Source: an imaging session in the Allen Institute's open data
# A motor cortex neuron that bursts again after the water it was meant to earn

For fourteen minutes, one neuron in a mouse's motor cortex controlled a water spout. The more active the cell, the faster the spout approached the mouth. One would expect such a cell to burst just before the spout arrives. This one typically burst three times in a successful trial: at the starting tone, during the approach, and after the water. The third burst was about as large as the second, although it could no longer earn anything. It was largest when the mouse had been licking a dry spout for a second or more.

The cell showed no clear sign of learning its job. Its spontaneous activity was already enough to win most early trials, and when its baseline brightness sank by about a seventh and its bursts grew scarcer, the rewards stopped. The session therefore shows what a neuron brings to a brain-computer interface: responses to sound and outcome, a set of established partners, and a rate of bursting that failure did not raise.

## The circuit and the task

Layer 2/3 of motor cortex is a recurrent network that combines input from the thalamus and other cortical areas and passes it to the output neurons below. Making reward depend on one of its cells, the conditioned neuron, tests whether the brain can find that cell and drive it. Often it can. In a closely related task, Daie and colleagues (2026, bioRxiv preprint) found that conditioned neurons roughly doubled their response within 40 trials while most neighbours changed little.

Here a two-photon microscope followed 27 hand-picked cells, 150 µm deep in primary motor cortex, at 58 images per second. The mouse was a three-month-old male on water restriction. It carried a Cas9 transgene, which marks no cell class. The records do not give the cell types, the calcium indicator, any gene edit or the amount of earlier training.

After about 100 seconds of recording at rest, the mouse did 71 trials and won 43. Each began with a tone. The conditioned neuron's brightness above a fixed threshold then set the spout's speed, with a delay of about 50 ms. If the spout covered 7 mm within ten seconds, the next lick released water. The tongue could reach the spout at about 6 mm, so most rewards were preceded by some dry licks. After a reward, the next trial also waited until the cell had stayed below a set level for 0.2 seconds. After eight easy trials the gain, the speed produced by a given brightness, was cut by 43%.

Activity below is brightness as a percentage above each cell's floor, its slowly changing level between bursts. A burst is a calcium transient, an indirect sign of spiking. All measurements come from this one session.

## The tone reaches the cell within a tenth of a second

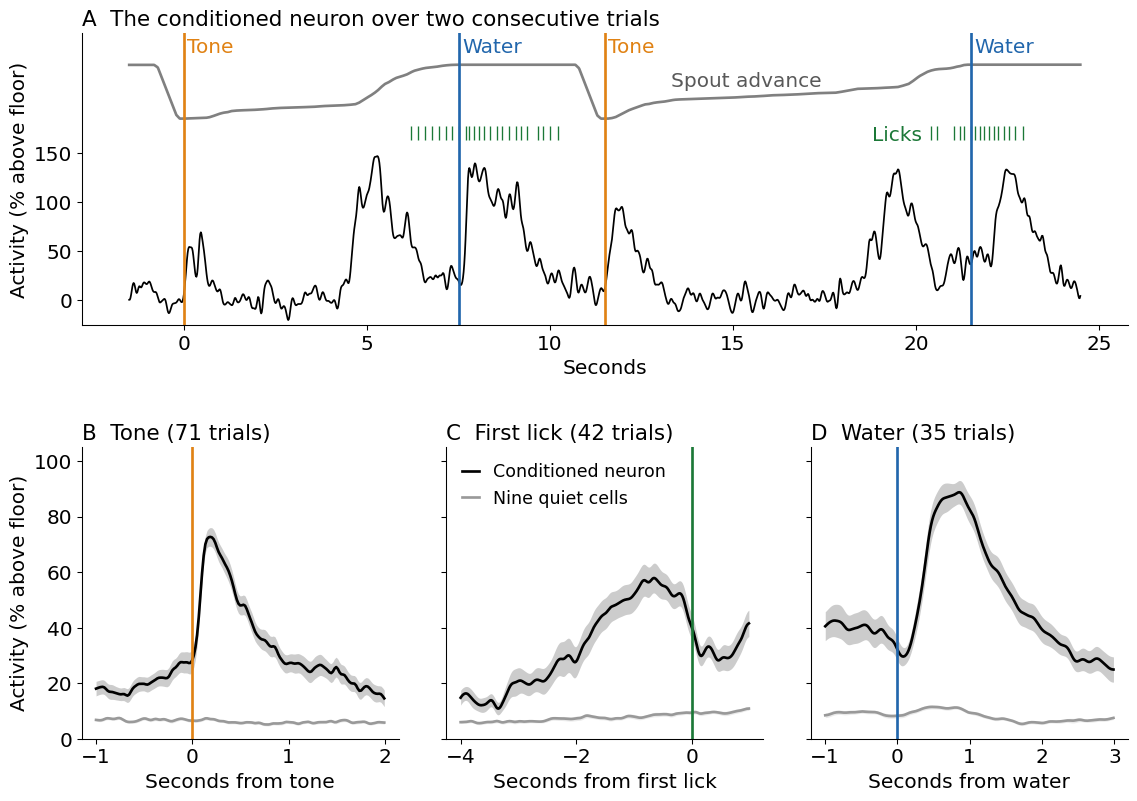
The top panel shows two clear trials, and the lower panels show averages. At the tone, the conditioned neuron's activity rose by 43 percentage points. It was halfway up within about 90 ms, peaked at 190 ms and had mostly subsided by 700 ms. It rose by more than 15 points on 58 of 71 trials, and the response showed no trend across the session. It was not simply a rebound from enforced quiet: after failed trials, when no quiet was required, it still averaged 35 points.

Few of the other cells shared this response. Four rose reliably, by only 3 to 12 points, and one fell slightly. Nine nearly inactive cells, which serve as a gauge of background glow and image movement, stayed flat. The tongue never touched the spout in that first second. The spout's withdrawal was not the main trigger either: it began between 0.4 and 0.8 seconds before the tone, and the burst kept time with the tone.

Other work has traced a fast route by which an auditory go cue reaches motor cortex through the midbrain and thalamus (Inagaki and colleagues, 2022, Cell). Input of that kind is a plausible source, although a quick twitch evoked by the sound could also contribute. The burst gave the mouse a head start, with the spout typically covering 1 mm in the first second. Daie and colleagues deliberately chose cells with weak trial-start responses, because such a head start makes the task easier.

## Water brings a separate burst, as large as the one that earned it

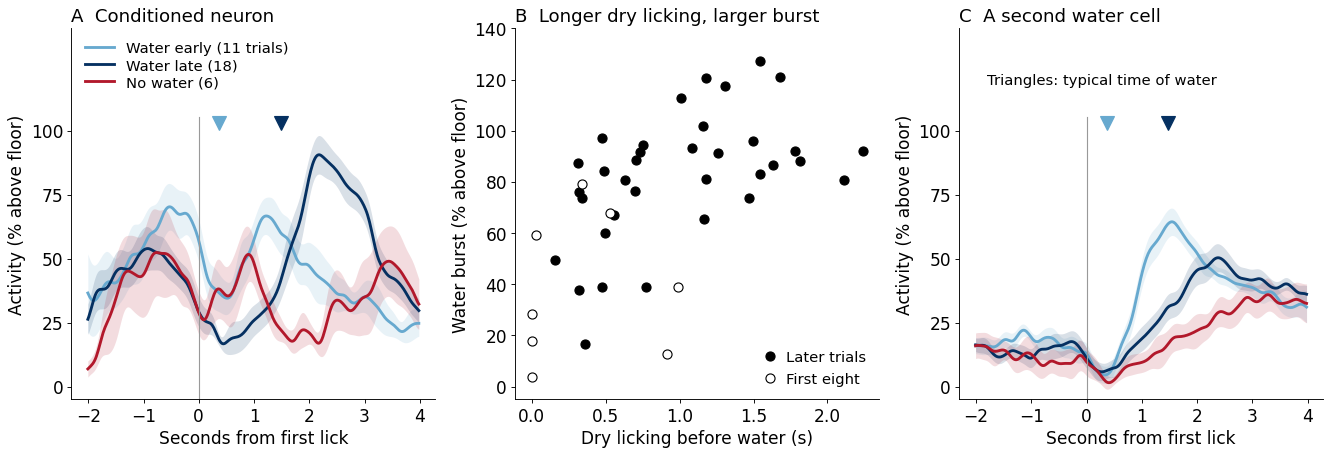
On the 35 rewarded trials after the gain was cut, the conditioned neuron was at about 35% when water came, its approach burst usually fading. It then climbed again, reaching half height after 0.4 seconds and peaking at 89% after 0.9 seconds. On 28 of the 35 trials the cell was more active just after water than in the last second of the spout's travel.

In the averages this burst looks the largest of the three, but approach bursts vary in timing and averaging flattens them. Taken trial by trial, the peaks averaged 84% at the tone, 106% during the approach and 108% after water. The water burst topped the approach burst on only 19 of the 35 trials.

The variable stretch of dry licking separates water from the start of licking (panel A). Whether water came about 0.4 or about 1.5 seconds after the first lick, the burst rose 0.4 seconds after the water. On six failed trials the mouse licked repeatedly and got nothing. At matching times in those bouts the cell averaged 28%, against 82% with water. Those bouts did contain a smaller rebound, to about 50%, so water is not the only thing that can reactivate the cell.

Brain movement is an unlikely cause. Licking displaced the tissue by roughly 3 µm, about equally before and after water, and the quiet cells brightened by only 2 points.

Five of the 27 cells rose reliably after water, but only one other rose comparably (panel C). This second water cell ignored both the tone and the approach. It reached 48% with water and 20% at matching times without, although it crept upward late in dry bouts too. Its response had halved 2.5 seconds after water, against 1.3 seconds for the conditioned neuron.

Reward responses are known in several cell classes of mouse motor cortex (Lee and colleagues, 2022, eLife). Daie and colleagues attributed their conditioned neurons' increased activity after reward to lingering activity from the approach. In this cell it is a new event, with a trough before it. Its trigger could be the water, the click of the valve or the switch to drinking, since the mouse licked about twice as fast with water as without.

## The water burst grows with the wait

The conditioned neuron did not answer every drop equally (panel B above). After less than 0.6 seconds of dry licking, its burst averaged 56% over 17 trials. After more than a second, it averaged 96% over 18 trials. The rank correlation between dry licking time and burst size was 0.61. In the eight easy trials, when water came quickly, the burst averaged only 39%, but the relation held without them (0.51). Neither time in the session nor the length of the trial explained it.

The second water cell reached much the same level whatever the wait (rank correlation −0.02). Because it had already crept upward during long waits, its rise at the water actually shrank, from 48 to 25 points. The sizes of the two cells' responses were not reliably related from trial to trial. A general surge of arousal, which should lift both, fits poorly.

Two mechanisms are plausible, and both are guesses. The cell might report something like surprise, with each dry lick lowering the expectation of water. More simply, it might be inhibited or fatigued just after its approach burst and need about a second to recover, so that early water finds it unready. The two are entangled because the cell partly set its own wait: when it fell quiet, the last millimetre took longer. For a given wait, though, more activity beforehand did not mean a smaller burst, as simple fatigue would predict. Water delays set by the experimenter, along with omitted rewards, would help to tell the accounts apart.

## The cell's burst fades as licking recruits others

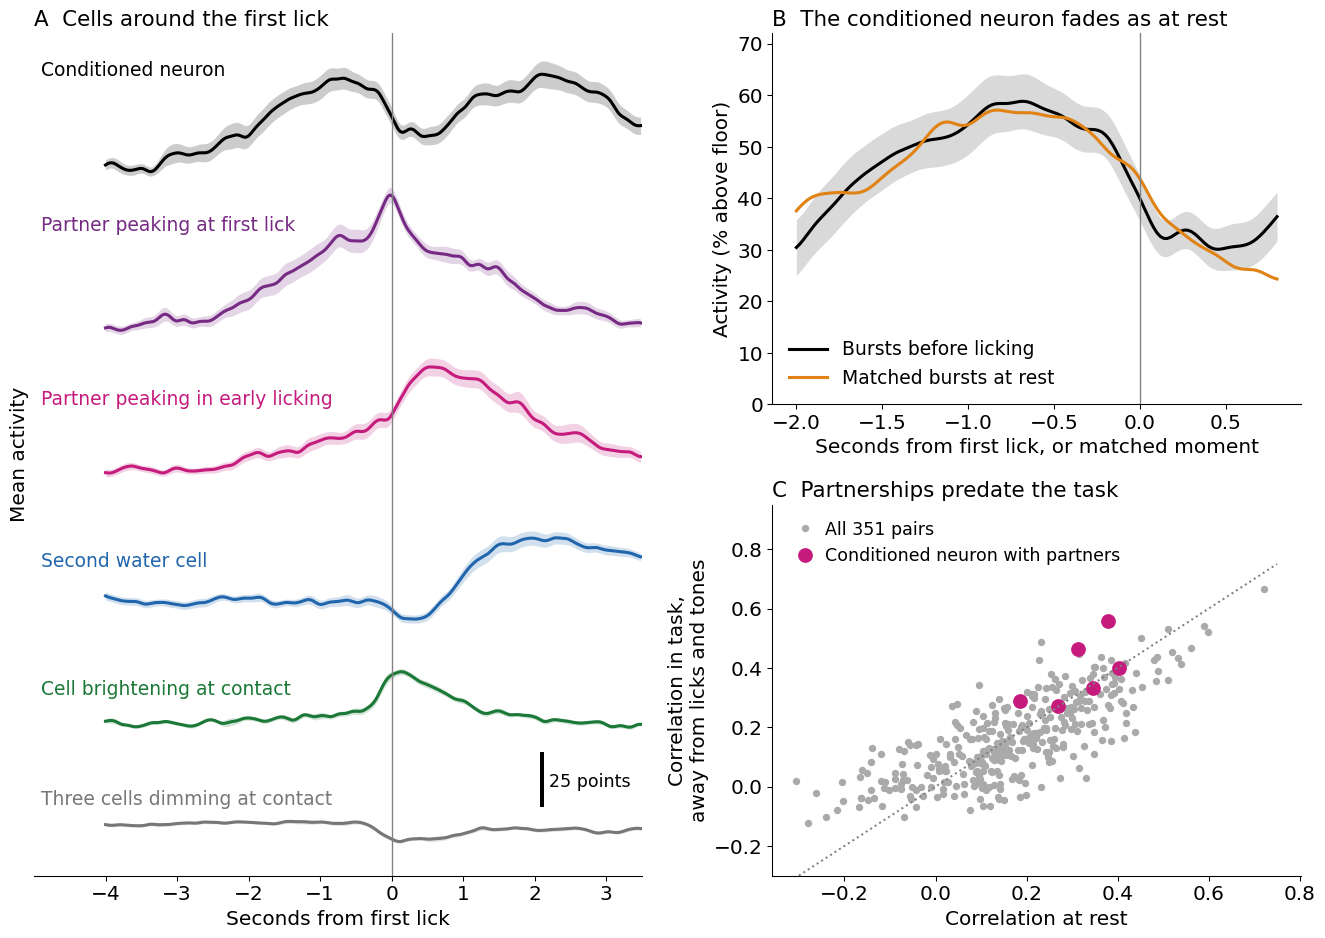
Activity built up well before the tongue touched the spout (panel A). Across 42 trials with licking, the conditioned neuron rose from 15% to 58%, passing half height 1.8 seconds before the first lick and peaking 0.7 seconds before it. Twelve of the 27 cells rose during this period, and nine still did once the shared background glow was discounted.

The conditioned neuron fell as licking began, from 55% to 30% on average, with a drop on 31 of the 42 trials. Licking need not have switched it off. At rest, bursts with a similar build-up fell just as far, from 54% to 31% (panel B), and bursts in the task that led to no licking did much the same. Its lead is also partly built into the apparatus: its burst is what brings the spout within reach, so it must come before contact.

Ten other cells brightened as the conditioned neuron faded, and the cells differed in their timing. One built up to a sharp peak at the moment of contact, and another peaked 0.6 seconds into licking. Among 14 modulated cells, the order of recruitment repeated in alternate trials (rank correlation 0.93). Some of this repeatable pattern may be tissue movement. One cell brightened abruptly 0.2 seconds before contact, in near mirror image to three others that lost about 10% of their brightness, as cells would if they slid into and out of view.

Motor cortex is known to switch from preparing a movement to executing it, but the conditioned neuron's rise and fall need no such explanation. The timing of the other cells is not imposed so directly, and it may reflect successive stages of a mouth or postural movement.

## Its partners were in place before the task

At rest, the conditioned neuron already fluctuated with six partners, at correlations of 0.19 to 0.40. Its average correlation with the other 20 cells was −0.04. During the task, those six were among its seven closest companions. All six joined the build-up before licking, and the four other cells that rose at the tone were all partners.

The same stability held across the sample (panel C above). The pattern of correlations among all 351 pairs at rest matched the pattern in the task at 0.66. Away from licks and tones the match was 0.77. Discounting background glow did not weaken the resemblance. The strongest shared fluctuation accounted for about a quarter of the variance in both states, 24% at rest and 27% in the task, leaving most activity to smaller groups, single cells and noise.

The second water cell belonged elsewhere. It was weakly opposed to the conditioned neuron at rest (−0.26) and unrelated to it in the task away from licks and tones (−0.02). Water thus recruited two cells that otherwise did not rise and fall together.

The task seems to have used an existing group, probably held together by common input or recurrent connections. That common input could be a fidget the mouse makes both at rest and at work. Cell positions were unavailable, so whether partners are also close neighbours is unknown.

## Spontaneous bursting could win most early trials, and it did not increase

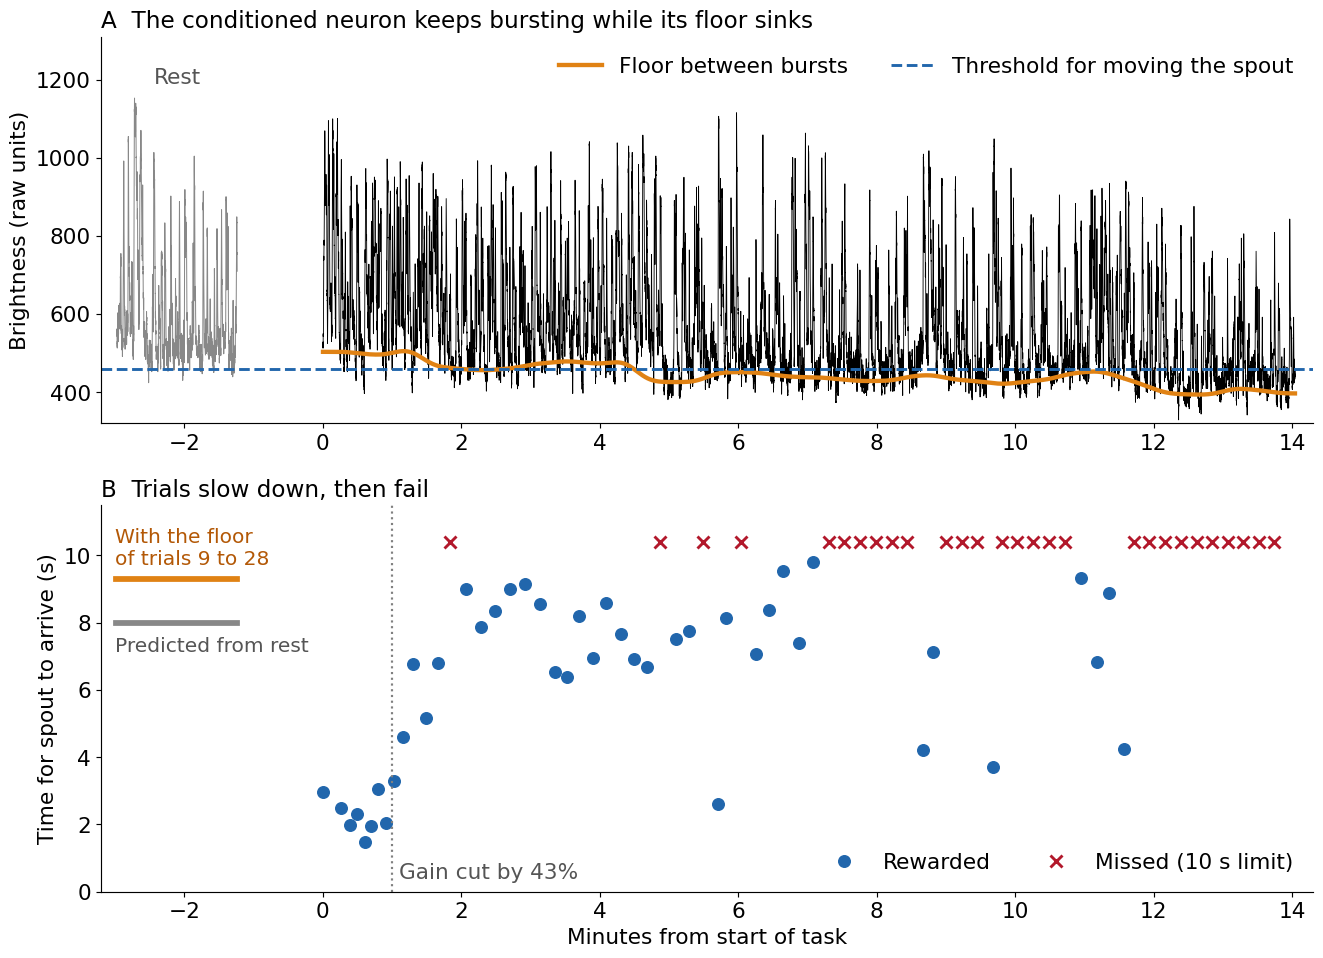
The first eight trials took a median of 2.2 seconds, and the conditioned neuron averaged 56% during them. That is well above its resting level, though such short trials consist of little besides the tone and approach bursts. Once the gain was cut, its activity during trials averaged 25% over the next 20 trials, 27% over the following 12 and 21% over the last 31. At rest, with no task at all, it had averaged 24%. Its tallest approach bursts stood further above the sinking floor in the middle stretch, but were scarcely brighter.

Had the resting activity driven the spout at the reduced gain, the spout would have arrived in a median of 8.0 seconds, beating the deadline about 89% of the time. The floor was 4 to 5% higher at rest than in the 20 trials after the cut, however, and with their floor the same activity would have taken just over 9 seconds and won about 70%. In those trials the mouse took 7.3 seconds and won 19 of 20, helped by the tone burst. It did somewhat better than this rough benchmark, but its high success rate says little about voluntary control.

After a quiet second, the cell began a new burst at a rate of 0.34 per second at rest. The rate was similar, about 0.4, in the 20 trials after the cut, and then halved to 0.2 for the remainder of the session. The approaching spout did not clearly summon bursts. From the farthest to the nearest stretch of its path, the rates were 0.18, 0.27, 0.27 and 0.23, with no reliable trend among about 70 bursts. The smooth average ramp before licking is probably made largely of irregular bursts, lined up by the fact that a burst tends to finish the journey.

One possible reason for the lack of learning is that the early rewards carried little instruction: whatever the circuit was already doing worked. The session was also short, and it cannot show that this cell was untrainable.

## A sinking floor and scarcer bursts turned success into failure

The mouse won 27 of its first 28 trials, 9 of the next 12 and only 7 of the last 31. It lost the final ten in a row.

Early on, the conditioned neuron's floor lay at or above the threshold, so the spout crept forward even between bursts. Between the 20 trials after the gain cut and the last ten, the floor fell by 14%. The median fall for the other cells was 2%, although one fell by 13% and another brightened by nearly 10%. The creep slowed from 0.47 to 0.20 mm per second, in a task that demands an average of 0.7.

With the earlier floor restored and the bursts left as they were, the 24 late misses would each have gained about 2 mm. Between 7 and 13 would have succeeded, depending on whether the bursts are assumed to have dimmed along with the floor. The floor thus accounts for roughly half of the lost speed. The rest came from less bursting: the share of trial time that the cell spent active fell from 44% to 32%.

The mouse had not simply lost interest in water. It collected every reward and licked on every failed trial in which the spout passed 6 mm, most recently twelve minutes in. After that the spout stayed too far away to test its motivation.

Why the floor sank is unresolved. Uniform bleaching would have dimmed all the cells alike, whereas slow drift of the tissue could dim some and brighten others. Over that span the image drifted by less than 2 µm along each axis, which could still matter for a cell at the edge of the focal plane. A real decline in steady background firing is also possible, but beyond their shared downward trend the floor did not reliably follow recent rewards.

## What this cell suggests

The interface treated the neuron as a single dial, but at least three influences turned it: a fast signal tied to the tone, intermittent bursts shared with an established group, and a late signal tied to water. Only the first two could move the spout. It is tempting to think that a cell which is active both before and after success is well placed to strengthen the inputs that earned the reward. This cell had that pattern on dozens of trials, and over fourteen minutes its useful activity did not grow.

